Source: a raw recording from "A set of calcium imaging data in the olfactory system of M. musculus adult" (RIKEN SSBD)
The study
Two-photon GCaMP imaging in living adult mice of olfactory sensory neurons and of mitral/tufted cell dendrites in olfactory bulb glomeruli, under controlled nasal airflow. Series vary airflow rate, odor, dilution, and periodic versus continuous airflow.

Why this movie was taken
It is one trial of a concentration series, in a tracheotomized mouse, with butyric acid 1:900 (odor and dilution inferred from the file label). Mitral/tufted cells express GCaMP3; dendrites in glomeruli are inferred. Artificial sniffing is one cycle per 0.6 s (inferred). Stimulus times are not recorded; onset near 55 s is inferred from sampled trials of the series. Both panels show the same 509 x 24 µm strip. Top: fluorescence, fixed contrast, gamma 0.8, lightly smoothed. Bottom: dF/F against the mean of 48-53 s, 4 µm blur: black no change, red +30%, yellow +80%, white +150% or more, blue -25%, cyan -50%. The fixed scale can clip; detector offset is not subtracted; motion and bleaching are uncorrected. 207 frames, 0.106 s apart, each the mean of 3 scans, cover 48.0-69.8 s of a 73 s recording.

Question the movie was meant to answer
Does fluorescence in this strip change around odor presentation, and if so where, when and in which direction?

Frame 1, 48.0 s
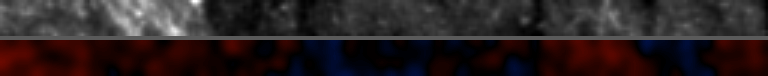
Mitral and tufted cells, the output neurons of the olfactory bulb, each send an apical dendrite into a single glomerulus, where it branches into a tuft and receives glutamate from sensory axons that share one odorant receptor. Periglomerular and short-axon cells shape that drive, partly through inhibition within and between glomeruli. GCaMP3 in the tufts reports calcium entering with spikes and synaptic depolarization, so an odor can raise it in some glomeruli and lower it in others. Tracheotomy uncouples breathing from nasal airflow, and the imposed 0.6 s cycle sets when butyric acid can reach the receptors. Airflow alone can also drive some sensory neurons mechanically.

The strip probably crosses several glomeruli: textured neuropil is split by narrow dark gaps, likely glomerular borders or vessels, and one brighter, streaked patch suggests densely packed or strongly labelled dendrites, which need not be more active. About 7 s before the inferred odor onset, the tufts sit near baseline. Modest rises, mostly below 30%, occupy one end of the strip and a territory toward the other, with slight dips between them. These could be sniff-coupled or spontaneous calcium activity, but one frame cannot separate that from noise, motion or early bleaching.

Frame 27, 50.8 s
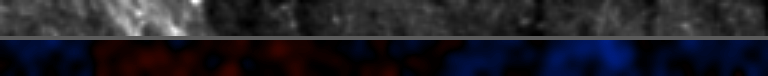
The tufts are still in their pre-odor state, without lasting change, but many already cycle with a period close to the imposed 0.6 s airflow. Calcium in the bright, streaked dendrites swings about 10-13% either side of baseline, with highs near 48.4, 49.1, 49.7 and 50.2 s and lows between. The outer neuropil beyond them and the neuropil just inside the narrow territory follow at about half that size, some 0.05-0.1 s later. The narrow territory toward the other end lags by about 0.2 s and rises most, to +14%, at 49.9 s. The broad middle moves only 1-2%.

Sniff-locked baseline activity is known in mouse bulb output neurons, driven partly by mechanosensitive sensory neurons (PMC7378796), and airflow is the likely driver here. Territory-specific delays would then reflect when each glomerulus receives its input. The reversals rule out bleaching as the main cause. The dendrites hold their lateral positions, although small axial pulsations remain possible. An odor response would have to outlast or exceed this cycling.

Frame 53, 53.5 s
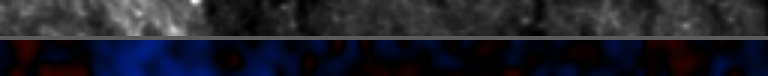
Mitral and tufted dendrites still show no lasting change before the inferred odor onset; their airflow-like rhythm simply continues. The streaked tufts complete one swing about every 0.6 s, with highs of +10-12% near 50.9, 51.5, 52.0, 52.7 and 53.3 s and lows of about -12 to -14% between, and are just passing below baseline again. The dim neuropil beside them follows at roughly half the size.

Timing stays glomerulus-specific. The outer neuropil peaks slightly after the streaked tufts and sags to about -12% at 52.4 s before recovering to +10%. The narrow territory, which swings about 5%, trails the streaked tufts by about 0.2 s, a third of a cycle. The broad middle neuropil stays within 1-2%.

Airflow-driven sensory input arriving at different delays, perhaps shaped by local inhibition, could produce this pattern. Pulsatile axial motion from heartbeat or tracheal breathing remains an alternative, but would have to act with a different delay and size in each territory.

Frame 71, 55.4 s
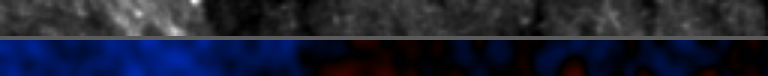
Mitral and tufted dendrites keep cycling around baseline, with no sustained odor response yet. The bright, streaked tufts reach +11-12% at 53.8, 54.5 and 55.1 s and about -12% at 54.1, 54.8 and 55.4 s, as the imposed 0.6 s cycle would predict. Amplitude and timing have hardly changed since 48 s, so the drive is stable.

The narrow territory keeps trailing the streaked tufts by about 0.2 s rather than opposing them, low at 53.8, 54.4 and 55.0 s and slightly positive in between. Its inner neighbour follows the streaked tufts by about 0.1 s. Different sensory delays or inhibition could set such phases; pulsatile motion remains possible.

At 55.4 s, just after inferred odor onset, the outer neuropil is near -9%, in step with the streaked trough. It has dipped as low in earlier cycles, so this is still ordinary cycling and gives no sign of odor-driven suppression.

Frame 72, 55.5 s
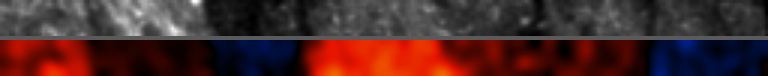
Mitral and tufted dendrites in the broad middle neuropil now respond for the first time: their calcium signal jumps from near baseline to roughly 35% above it within one 0.1 s step. This territory had stayed within 1-2% through every earlier cycle, so the rise far exceeds the pre-odor wavering. Its timing just after inferred odor onset suggests butyric acid has reached the sensory neurons feeding it, probably triggering a synchronized burst that opens voltage-gated and NMDA-type calcium channels in the tufts.

The outer neuropil beside the streaked tufts climbs from its trough to about +20%, beyond its earlier cycle highs of about +13%. The neuropil adjoining the middle on the other side already rises to about +13%. The streaked tufts recover only to about +4%, within their usual range, while the dim territory and the far end stay slightly low, possibly from weak input or cycle phase.

Abrupt territorial borders without lateral shift favour glomerular input over motion, but persistence over following cycles must confirm it.

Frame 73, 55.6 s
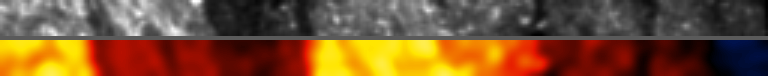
Two groups of tufts are now strongly driven: calcium signal in the broad middle neuropil more than doubles its rise, from about +35% to almost +80%, and the outer neuropil beside the streaked tufts climbs from about +20% to +70%. Both are several times the pre-odor swings, which strengthens the case for an odor response, though still within one cycle. Sensory axons probably keep releasing glutamate while tufts fire repeatedly and excite each other; because GCaMP3 lags calcium, part of this climb may report entry that began earlier.

The neuropil adjoining the middle territory, up to the next dark gap toward the far end, began to rise in the same step as the middle but more weakly, and now jumps from about +13% to +55%, lessening away from the middle. It may be a separate glomerulus with slightly weaker or slower input, or part of the same one.

The streaked tufts between the middle and outer responders reach only about +20%, so input looks glomerulus-specific. The dim territory also turns slightly positive, perhaps from cycle phase or scattered light, while the extreme far end stays slightly low.

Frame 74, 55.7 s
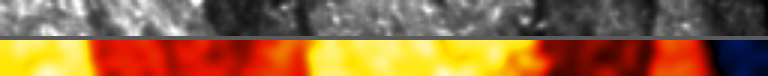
A third group of tufts is recruited: in the narrow territory just inside the far end, calcium signal jumps from about +8% to almost +40% in one 0.1 s step, roughly 0.2 s after the middle neuropil began to respond. Its dendritic spots brighten in place, favouring calcium entry over lateral motion. Later firing probably reflects lower-affinity receptors, sensory neurons that the odor reaches later, or inhibition that must first be overcome.

The middle and outer responders reach about +100%, and the neuropil adjoining the middle catches up to about +90%, so it may share the middle's input. The dim territory joins as late as the narrow one and unevenly: the half nearest the middle reaches about +40%, the other half just over +20%, suggesting it holds more than one unit.

The streaked tufts reach about +30%, more than double their earlier cycle highs, suggesting weak odor drive, though scattered light from strong neighbours could contribute. The inner neighbour of the narrow territory barely changes and the extreme far end stays slightly low, so recruitment remains selective.

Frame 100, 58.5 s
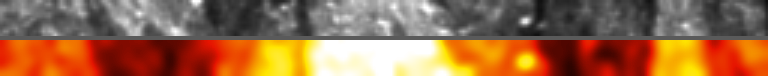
Persistence over about five cycles confirms the odor response, and the glomeruli now separate by time course and by phase. The middle tufts reach the +150% display ceiling by about 56.4 s and stay near it, so any sniff pulses there are hidden. The adjoining neuropil peaks near +140% at 56.6 s, then steps down each cycle to about +60%, probably from receptor adaptation or growing inhibition, while a compact spot inside it holds +75-105%. The extreme far end is recruited late, crossing +10% at 56.3 s and reaching almost +50% by 57.5 s.

Rhythmic drive continues: the outer neuropil swings from +40-45% to +80%, the narrow territory from about +65% to +85%, and the dim half nearest the middle from +70% to +110%, while the other dim half stays near +50%.

The streaked tufts peak near +40% at 56.6 s, then decline to swings of about +8 to +24%. Their timing has changed: they led the outer neuropil slightly before odor but now peak about half a cycle away from it, and the inner neighbour shifts similarly. Odor is known to advance mitral cell firing within the sniff (PMC7378796); retimed input or inhibition could act here. Being out of step with the bright outer neuropil, this signal is not simply its scattered light.

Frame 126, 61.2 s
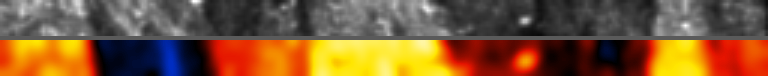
The odor response now runs down in some glomeruli while others keep their drive. The middle tufts leave the +150% ceiling and swing between about +90% and +115%, and the adjoining neuropil falls to +15-30%; its compact spot holds +45-75%. The outer neuropil instead keeps pulsing from about +35% to +72-79%, and the narrow territory still peaks at +75-83%, with only slight decline. The far end eases from almost +50% to +35%. Receptor adaptation or local inhibition that differs between glomeruli could explain this; a general loss of odor could not.

The streaked tufts have lost their weak odor rise and cycle around baseline, reaching +4 to +9% near 59.5, 60.2 and 60.8 s and -5 to -12% between. They still peak about half a cycle from the outer neuropil, and now roughly with the middle, whose pulses have become visible. This fits sniff-timed input with glomerulus-specific delays, although pulsatile motion remains possible.

The streaked troughs are no deeper than before odor, but the peaks are lower, and one thin band stays negative. Mild suppression is possible.

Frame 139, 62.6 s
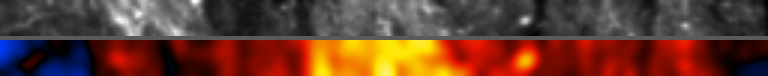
Tufts in several glomeruli are losing their drive together, as if a shared input has stopped. The outer neuropil makes one more, smaller pulse, to +55% at 61.6 s, then falls without another peak to about +6% by 62.2 s and about 6% below baseline now. The narrow territory still pulses on its way down, peaking at about +75, +64 and +42% and reaching +20% now. Both dim halves drop to +15-20% and the far end to near zero. Odor removal near 62 s would explain this, though a change in airflow could too. The outer undershoot may reflect lingering inhibition, reduced sensory drive or a baseline-phase trough.

The middle tufts still peak near +95-100% at 61.4 and 62.0 s, then sink to about +65-70%. Lingering odor on sensitive receptors or prolonged firing could sustain them; the compact spot also persists near +55%.

The streaked tufts dip to about -9% at 61.6 s, rise to +8% at 62.1 s, fall back only to about zero and now reach about +11%. Their lowered peaks have therefore recovered, which weakens the case for suppression there.

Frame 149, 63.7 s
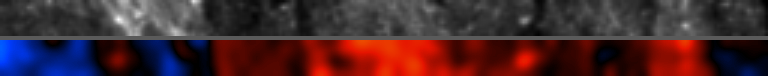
Calcium keeps draining from the mitral and tufted tufts, and the middle glomerulus recovers in steps: its signal falls from about +70% to under +30% over 1.1 s, with small rebounds near 62.7 and 63.2 s, one airflow cycle apart. GCaMP3 typically decays within several hundred milliseconds, so indicator lag alone may not explain this tail; lingering odor or slowly fading transmitter release probably adds to it. The compact spot falls in parallel, to about +25%, and both dim halves settle near +10% after a brief rise at 62.8 s.

The outer neuropil sinks to about -14% by 63.3 s and stays there without a clear peak, so a baseline-phase trough looks unlikely. Before odor its mean drifted by well under 1% in 5 s, so ordinary bleaching cannot easily produce a drop this quick. In other bulbs, suppressed mitral/tufted calcium usually accompanies reduced glutamate release (PMC8059884), which could apply here; lingering inhibition or a slight focal shift remains possible.

The narrow territory still swings, from about +32% at 62.9 s to +7% at 63.3 s and +25% at 63.6 s. The streaked tufts cycle weakly, between about +11% and -3%.

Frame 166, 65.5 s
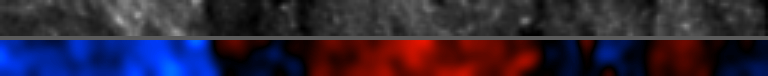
The middle tufts keep receiving rhythmic drive while their calcium drains slowly. Their signal peaks at about +41, +36 and +33% at 63.9, 64.5 and 65.0 s, with troughs falling from +21% to +14%; the compact spot follows closely. Because this territory moved only 1-2% before odor, each airflow pulse may carry residual butyric acid or act on still-excitable tufts; pulsatile motion is less likely but not excluded. The adjoining neuropil pulses more weakly, up to about +20%, some 0.15 s after the middle.

The narrow territory peaks about half a cycle from the middle, with highs weakening from +18% to about +11%. The dim neuropil settles near baseline.

The streaked tufts slide below baseline within two seconds, with cycle highs of -5 to -7% and a low near -19% at 65.5 s, and so join the persistently low outer neuropil. Before odor they drifted by only about 0.3% per second, so steady bleaching is too slow to be the main cause. Suppression, reduced sensory drive or a local axial focal shift remain possible; the dendrites have hardly moved sideways.

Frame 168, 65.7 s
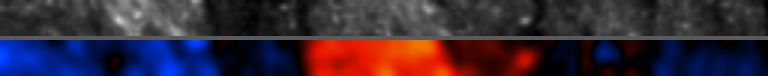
The middle tufts receive another pulse of drive: their calcium signal climbs in two steps, from about +14% at 65.5 s to roughly +35% at 65.7 s. The rise comes about 0.6 s after the 65.0 s peak, so it fits the imposed airflow cycle. So fast an upstroke needs new calcium entry rather than slow indicator decay, probably from sensory axons releasing glutamate as residual butyric acid or airflow reaches them.

At this moment the pulse stops sharply at the border with the adjoining neuropil, which is still easing from its own earlier pulse to about +10%, while the compact spot there holds near +20%. That split argues for differently timed input over shared tissue motion, and supports treating these as separate units.

The narrow territory falls from about +8% to 6% below baseline over the same steps, half a cycle away from the middle. The streaked tufts regain about 8 points, to -11%, and the outer neuropil stays near -15%, so their deficit persists with its cause unresolved.

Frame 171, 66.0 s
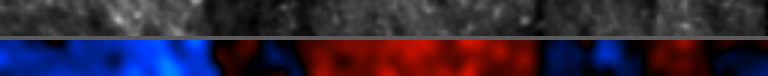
The pulse of drive in the middle tufts is over, and their calcium drains from roughly +35% to +16% in 0.3 s. GCaMP3 decay after sensory release pauses could account for a fall this fast, though local inhibition may help end the firing.

The adjoining neuropil receives its own pulse later: it climbs from about +10% to +20% by 65.8-65.9 s while the middle is already falling, then eases to about +16%. Late in the odor response the two had pulsed almost together, so this lag of about 0.15 s has appeared since the general drop near 62 s. Later sensory spikes as the odor clears, or inhibition that now delays firing, could set it; inhibition is one proposed source of late mitral/tufted responses (PMC6597857). The border now blurs because the two signals cross, and the compact spot sinks into its surroundings.

The narrow territory rises from about 6% below baseline to +9%, again opposing the middle. The streaked tufts slip from about -11% to -22%, with suppression, reduced drive and focal shift still unresolved.

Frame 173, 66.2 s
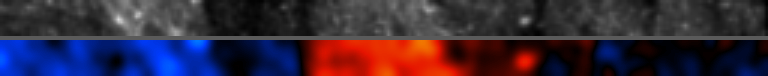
The middle tufts receive the next pulse of drive: their calcium signal stays near +16% at 66.1 s, then jumps to about +31% in one 0.1 s step. This comes about 0.5-0.6 s after the last upstroke, again fitting the imposed cycle. Troughs have sunk from about +21% at 64.3 s to +15%, while the peaks still reach about +35%. The slow component is therefore fading faster than the pulses, which suggests that each airflow pulse still evokes fresh glutamate release, from residual odor or still-responsive sensory axons.

The adjoining neuropil falls to about +9% as the middle rises, restoring the sharp border and supporting its separate, later timing. The compact spot inside it instead climbs from about +16% to +26%, so it is probably a dendritic process whose input timing is closer to the middle's.

The narrow territory drops to near baseline, keeping its opposition, and the dim neuropil dips slightly below. The streaked tufts and outer neuropil remain near -16%, the streaked tufts having regained part of their last dip; the deficit is still unexplained.

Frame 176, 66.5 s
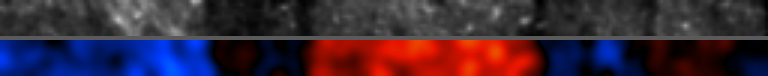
The neuropil adjoining the middle glomerulus fires its own delayed pulse, this time a stronger one. Its calcium signal goes from about +9% to +17% at 66.3 s, then jumps to about +32% at 66.4 s and holds there. This comes about 0.6 s after its last, smaller peak of just over +20% and 0.2 s after the middle tufts' upstroke, so it again follows one airflow pulse with a lag. Such a steep rise suggests synchronized but delayed firing; later sensory spikes, or inhibition that must first lift, would fit. Several dendritic spots brighten in place and the rise fills the neuropil up to its dark gap, favouring calcium entry, though a small focal shift is not excluded.

The middle tufts peak near +34% at 66.3 s and ease to about +23%, so the border between them blurs again. The narrow territory recovers from about -5% to just under baseline as the middle eases. The streaked tufts stay near -15% and the outer neuropil near -12%.

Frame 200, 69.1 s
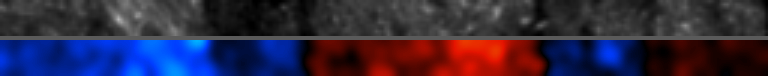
The middle tufts receive a pulse on every airflow cycle, at an almost constant size: peaks of about +32-36% at 66.9, 67.5, 68.1 and 68.6 s alternate with troughs near +15%, reaching +11% now. The slow drain seen earlier has nearly stopped, so most of what remains is renewed with each cycle. The narrow territory keeps opposing it, at about +3 to +8% in the middle's troughs and about -4% at its highs.

The inner part of the adjoining neuropil grows more active. Its pulse, about 0.15 s after the middle's, rises from about +32% at 66.5 s to +43-49% from 67.0 s on, and its troughs from about +16% to +24%. A bright process within it reaches about +65%. Waning inhibition or recovery from receptor adaptation could explain this growth, though a focal shift remains possible. The compact spot is smaller in amplitude and still peaks only slightly after the middle.

The streaked tufts no longer sink appreciably: they cycle between about -11 and -25%. A deficit that levels off does not look like continuing bleaching, but suppression, reduced drive and focal shift remain open. The dim neuropil drifts slightly below baseline.

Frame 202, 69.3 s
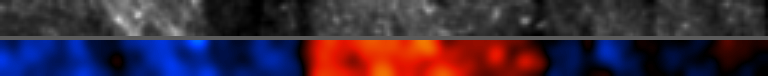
The middle tufts receive another pulse of drive: their calcium signal climbs from about +11% to +24% and then +34% in two 0.1 s steps. This upstroke comes about 3 s, or five 0.6 s cycles, after the one at 66.2 s, so the tufts remain locked to the airflow some 7 s after the drop near 62 s. They barely followed airflow before odor, so residual butyric acid may still be reaching their sensory neurons, although a lasting rise in excitability would look similar.

The inner part of the adjoining neuropil does the reverse, falling from about +29% to +20%, which again suits separately timed units better than shared tissue motion. The narrow territory sinks from about +6% to just below baseline, keeping its opposition.

The streaked tufts rise from about -25% to -12%, their usual swing within a cycle. Some input probably still modulates them around a lowered level, which reduced drive, suppression or a focal shift could explain.

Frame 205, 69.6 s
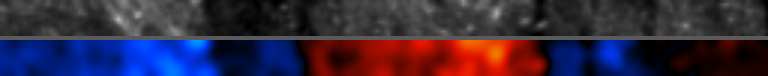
The pulse in the middle tufts ends and passes to the neighbouring unit. Middle calcium drains from about +34% to +16% in 0.3 s; the part beside the dim territory falls to about +10%, but it has run lower than the rest through the preceding cycles, so this probably shows weaker drive there rather than branches stopping at different times. Indicator decay after sensory release pauses could explain the fall.

The inner part of the adjoining neuropil instead jumps from about +20% to +36% at 69.4 s, reaches about +42% and is still near +35%, strongest around a bright process that brightens in place to about +50-60%. This lag of 0.1-0.2 s, five cycles after the similar jump at 66.4 s, supports delayed firing on each airflow pulse over a random focal shift.

The narrow territory turns slightly positive as the middle falls, keeping its opposition. The streaked tufts lose their cyclic recovery, sinking from about -12% to -22%. Bleaching cannot explain such quick reversals, and the lasting deficit beneath them has stayed level rather than deepening.

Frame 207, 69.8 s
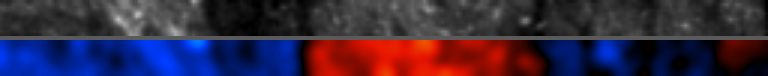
The middle tufts receive one more pulse of drive: calcium falls to about +12% at 69.7 s, then jumps to roughly +26% in one 0.1 s step. The upstroke comes about 0.6 s after the last, again fitting the imposed cycle. It fills the territory, including the part beside the dim neuropil, which rises from about +8% to +20%, so those branches share this input even though their signal is lower.

The inner part of the adjoining neuropil moves the other way, easing from about +35% to +20% as its delayed pulse ends. The narrow territory slips from about baseline to slightly below, while the far end stays weakly positive. Such alternation probably reflects separately timed sensory input and inhibition, though pulsatile motion is not excluded.

The streaked tufts recover from about -25% to -17%, and the outer neuropil stays near -16%. Both have cycled around a steady low level for more than three seconds, which argues against bleaching as the main cause. Reduced sensory drive, inhibition and focal shift remain unseparated at the movie's end.

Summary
Mitral and tufted tufts receive glutamate from sensory axons in their glomerulus, probably shaped by local inhibition; GCaMP3 reports the resulting calcium. From 48 to 55.4 s, the streaked tufts cycled about 12% either side of baseline every 0.6 s, with weaker swings in the outer, dim and inner territories and the narrow territory trailing by about 0.2 s, while the middle moved only 1-2%. At 55.5 s the middle jumped to about +35%, and it and the outer neuropil reached about +100% by 55.7 s. The adjoining neuropil began in the same step but more weakly; the narrow and dim territories followed 0.1-0.2 s later, and the far end from about 56.2 s.

Time courses then diverged: the middle exceeded +150%, the adjoining neuropil peaked near +140% and declined, the outer and narrow territories kept pulsing, and the streaked tufts rose only weakly and shifted their cycle by about half. Around 62 s most territories lost signal together, probably because odor ended. The middle drained slowly but kept pulsing to 69.8 s, the adjoining neuropil developed delayed, growing pulses, and the outer neuropil and streaked tufts settled about 10-25% below baseline.

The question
Yes, fluorescence changes, and the movie answers where, when and in which direction clearly for increases but only partly for decreases. The rise starts at 55.5 s, is strongest in the middle, outer and adjoining neuropil, and far exceeds all pre-odor swings for more than six seconds. The decline is general by 62.6 s. Afterward the middle and adjoining neuropil remain positive while the outer neuropil, from about 62.5 s, and the streaked tufts, from about 64 s, are negative. That deficit appears too quickly and then levels off too well to be mainly bleaching, given the very small pre-odor drift, but reduced drive, inhibition and axial focal shift are not separated. Attribution to butyric acid rests on inferred stimulus timing, since this trial alone includes no odor-free control, and clipping hides the middle's true peak.

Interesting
1. The middle tufts barely followed airflow before odor, yet pulsed on every cycle for some 7 s after the general drop, from about +15% to +35%. The adjoining neuropil pulsed almost with the middle late in the odor response but about 0.15 s later after 64 s, and grew again after 66 s. Residual odor, lasting excitability or altered inhibition could explain this. I am confident of the pulses and lag, not of the cause. Imaging sensory axons too, with measured odor clearance, airflow paused after odor and local GABA-receptor block, would separate them.

2. The streaked tufts cycled almost with the outer neuropil before odor but about half a cycle apart during it. Odor may retime their firing within the sniff, as reported for mitral cells (PMC7378796). The phase change is clear in the traces; its cause is a guess. Repeated odor and clean-air trials with a recorded airflow signal would test it.

3. The outer neuropil swung from strong excitation to a lasting undershoot within about one second, and the streaked tufts joined it about two seconds later. Reduced sensory drive is plausible, since suppressed mitral/tufted calcium usually accompanies reduced glutamate (PMC8059884); post-odor inhibition is another option, and confidence is low. Odor-free trials, a calcium-insensitive reference fluorophore, glutamate imaging and a longer recording would show whether it is focal shift and whether it recovers.

